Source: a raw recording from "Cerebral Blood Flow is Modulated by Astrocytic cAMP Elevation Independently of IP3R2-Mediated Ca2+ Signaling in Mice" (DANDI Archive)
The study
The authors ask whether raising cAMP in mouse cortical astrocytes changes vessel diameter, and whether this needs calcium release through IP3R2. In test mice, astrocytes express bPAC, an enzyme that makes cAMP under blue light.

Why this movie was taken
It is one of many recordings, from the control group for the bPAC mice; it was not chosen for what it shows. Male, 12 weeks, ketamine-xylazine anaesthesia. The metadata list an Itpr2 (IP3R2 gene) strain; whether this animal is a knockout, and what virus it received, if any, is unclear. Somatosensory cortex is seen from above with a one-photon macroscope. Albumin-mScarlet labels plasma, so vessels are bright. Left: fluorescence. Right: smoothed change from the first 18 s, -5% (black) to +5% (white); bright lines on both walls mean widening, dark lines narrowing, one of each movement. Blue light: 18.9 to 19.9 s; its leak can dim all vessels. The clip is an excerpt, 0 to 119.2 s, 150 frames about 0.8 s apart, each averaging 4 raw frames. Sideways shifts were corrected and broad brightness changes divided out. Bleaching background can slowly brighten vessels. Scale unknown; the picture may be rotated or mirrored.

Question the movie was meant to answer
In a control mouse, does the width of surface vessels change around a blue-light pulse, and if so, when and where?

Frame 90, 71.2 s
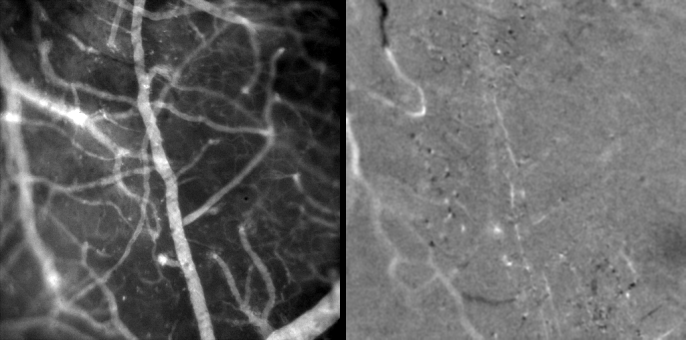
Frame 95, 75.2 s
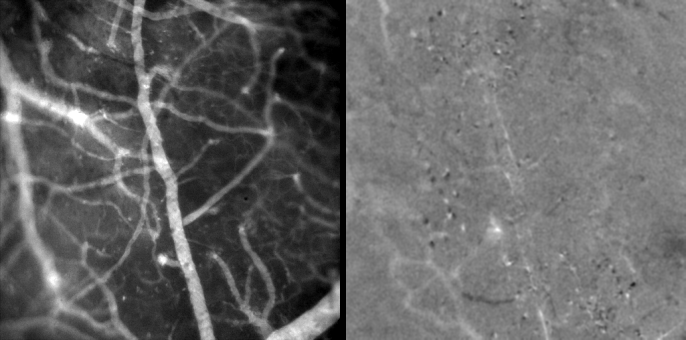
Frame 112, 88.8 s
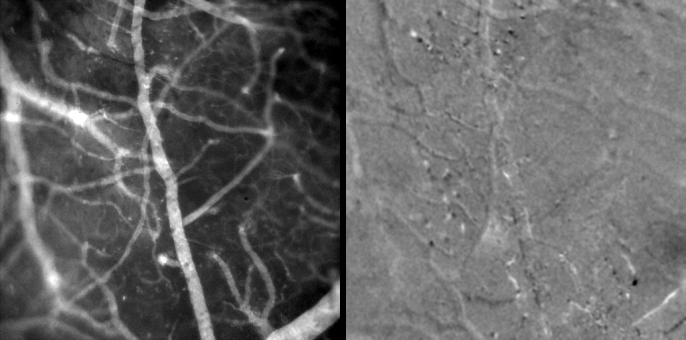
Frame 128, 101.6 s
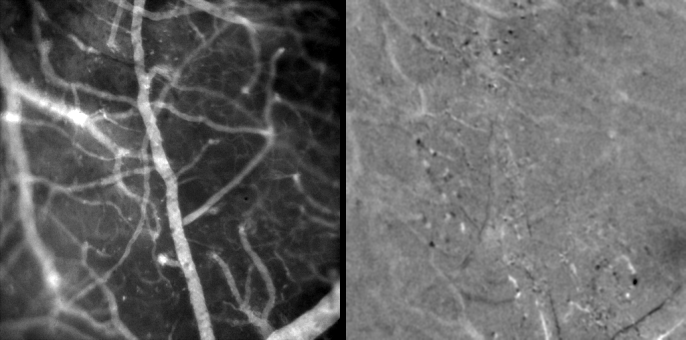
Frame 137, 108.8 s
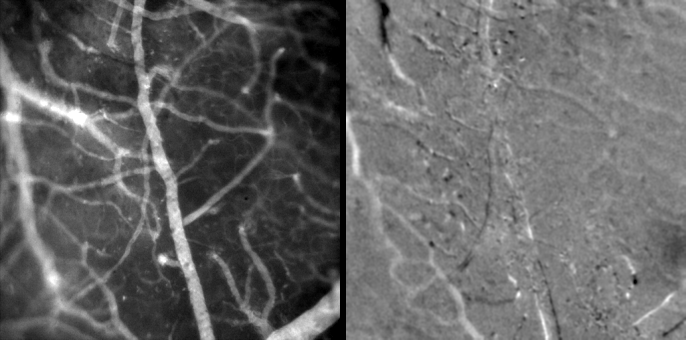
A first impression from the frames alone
A soft patch of labelled plasma appears at one point, spreads about a trunk width, then fades at its centre. Frames: a compact spot appears at about 68.8 s with nothing there before. It gains a halo by 75.2 s, and later its centre fades while the surround persists weakly to the end. It does not run along a lumen and does not reverse as the plasma streams do. Inference: a brief focal escape of albumin into tissue or a perivascular space. It lies right beside the slender vessel, a possible source. Alternatives are a deeper out-of-focus vessel refilling or a local focus change. It starts about 49 s after the light, and one event cannot link the two.

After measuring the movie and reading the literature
Blood plasma seems to leak beside a vessel
In one anaesthetised control mouse, labelled plasma protein appears to escape once, over about eight seconds, from a spot among tiny brain-surface vessels, spread into a patch and slowly fade.

What is untested comes first. There is no depth, second tracer or repeat view of this field, so it cannot be shown directly that label left the vessel. This is 1 event in 1 of 6 movies.

What is seen. In this control mouse, 68.8 s into the clip and 49 s after blue light, one point in a tuft of fine vessels beside the trunk brightens within a single frame, after a faint rise near noise. Total signal more than triples over about 8 s. The patch widens about threefold while its centre falls and its rim holds. The total then slips slowly, by 14% over 16 s and 33-42% by the end. The peak is 4.7% of local brightness.

Is it real? Yes. It is in both panels, with no shift above 0.07 px, no focus change and no regional brightness change. Averaging four raw frames blurs onset to about 0.8 s, and the broad-brightness correction may bend slow totals, but neither makes a local patch.

What it most likely is. A short release of labelled albumin followed by spread, at 0.78. With spread the model fits far better than without (2.74 against 5.07) and, counting parameters, better than a fixed shape with free amplitude. Several results go against a simple reading. No model reaches the noise. In the left sector the free fixed shape leaves the smaller residual. The total is not conserved. The half-width shrinks after 112 s. Late widening alone also occurred in 4 of 40 steps elsewhere. A deeper vessel refilling, out of focus, stays the main rival at 0.14.

Corrections to the first reading. The slender curved vessel is not where the light starts; that point is about 11 px away. It is an edge instead: 12-16 px out, the patch adds about 3-5 counts downwards and nothing to the left, beyond that vessel. This suggests a bounded perivascular or subpial space, which these images cannot prove.

Repeats. None of the 40 strongest sustained steps in the 5 other movies is a point growing into a lasting patch, while the same event inserted there scores well in 90-100% of trials. No rate can be given, and no tie to light, strain or virus.

What is known. The nearest paper opened shows plasma spreading and stopping within a minute or so after laser rupture. Leaks after photothrombosis, in disease or after stimulation are also known. What remains new is the timed start and stop of a leak nobody aimed for. The source paper could not be read; the record does not mention it. Surgical or light injury remains an ordinary possible cause.

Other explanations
1. A deeper, out-of-focus vessel refilling (0.14). For: haze at the site beforehand, early patch correlates 0.34 with it, vessel streams common, slight core recovery late, left-sector fit. Against: late patch correlates 0.13 with the haze; no-spread model much worse overall and downwards (5.07 against 2.74; 5.56 against 2.96); second mode is core-minus-surround with an early peak. Not excluded without depth.
2. A label-laden cell moving in, or bursting and unquenching (0.04). For: bright specks occur in these movies. Against: none at the site before, input lasts about 8 s.
3. Focus change or movement (0.02). Against: checks.
4. Processing artefact (0.02). Four-frame averaging blurs onset to about 0.8 s and registration can make paired bright/dark edges; dividing out broad brightness could distort slow totals (part of the late fall) or the zero level. None makes a local one-sign patch in one second. The right panel's smoothing was avoided by measuring the left. The excerpt hides what happened before and after.
5. A bleed with red cells: a sub-case of the leak. No dark core, no neighbour displacement beyond about 0.2 px; a small red-cell component is not excluded.

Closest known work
Nearest: PMC3197572 (opened by search terms): laser rupture of a penetrating arteriole; labelled plasma spreads over tens of seconds (time constant 17 s) and bleeding is limited by clotting. Same: abrupt point onset, spread in seconds, self-limiting. Differs: deliberate injury, dark red-cell core, two-photon. Left as new: onset without deliberate rupture, no visible red-cell core, one-sided patch; one event.
PMC7830159 (opened): bright plasma foci at capillaries after induced photothrombosis, scored every 15 min. Differs: ischaemia, slow sampling.
PMC13661524 (opened): surface-vessel leak of sodium fluorescein in Huntington model mice, imaged every 7.5 min. Differs: disease, small tracer.
PMC11257677 (opened): albumin leaves rat cortical vessels after 30 min limb stimulation. Differs: gradual, regional.
PMC12096159 (opened): spontaneous microbleeds in APP23 mice, found by MRI, not watched starting.
PMC9606131 (opened): the albumin label, used there to assess barrier permeability after LPS.
PMC10487464 (opened): similar macroscope and the same label; passages read mention no leak and give no pixel size.
PMC6019563 (abstract only): laser microbleed; says real-time detection of spontaneous microbleeds is difficult.

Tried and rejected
Slender vessel as source: first light is about 11 px away.
Slender vessel response: width 5.6-5.9 px and contrast 63-66 steady; edge drift 0.1-0.2 px too small to use.
"Total signal conserved": withdrawn, it falls slowly.
Physical diffusion coefficient: no scale, no good fit (1.16 px²/s overall, 1.74 down, 0.68 left).
Dark fine vessel lower in the field: no clear step in my trace, no claim.
Detector score as proof of absence: walls and lumens score up to 37.1, and some insertions scored low (minimum 9.9 in rec_16130163, -2.9 in rec_16130193); the gallery was needed.
Earlier gallery of only 10 other-movie steps replaced by 40.
First script failed on an import.

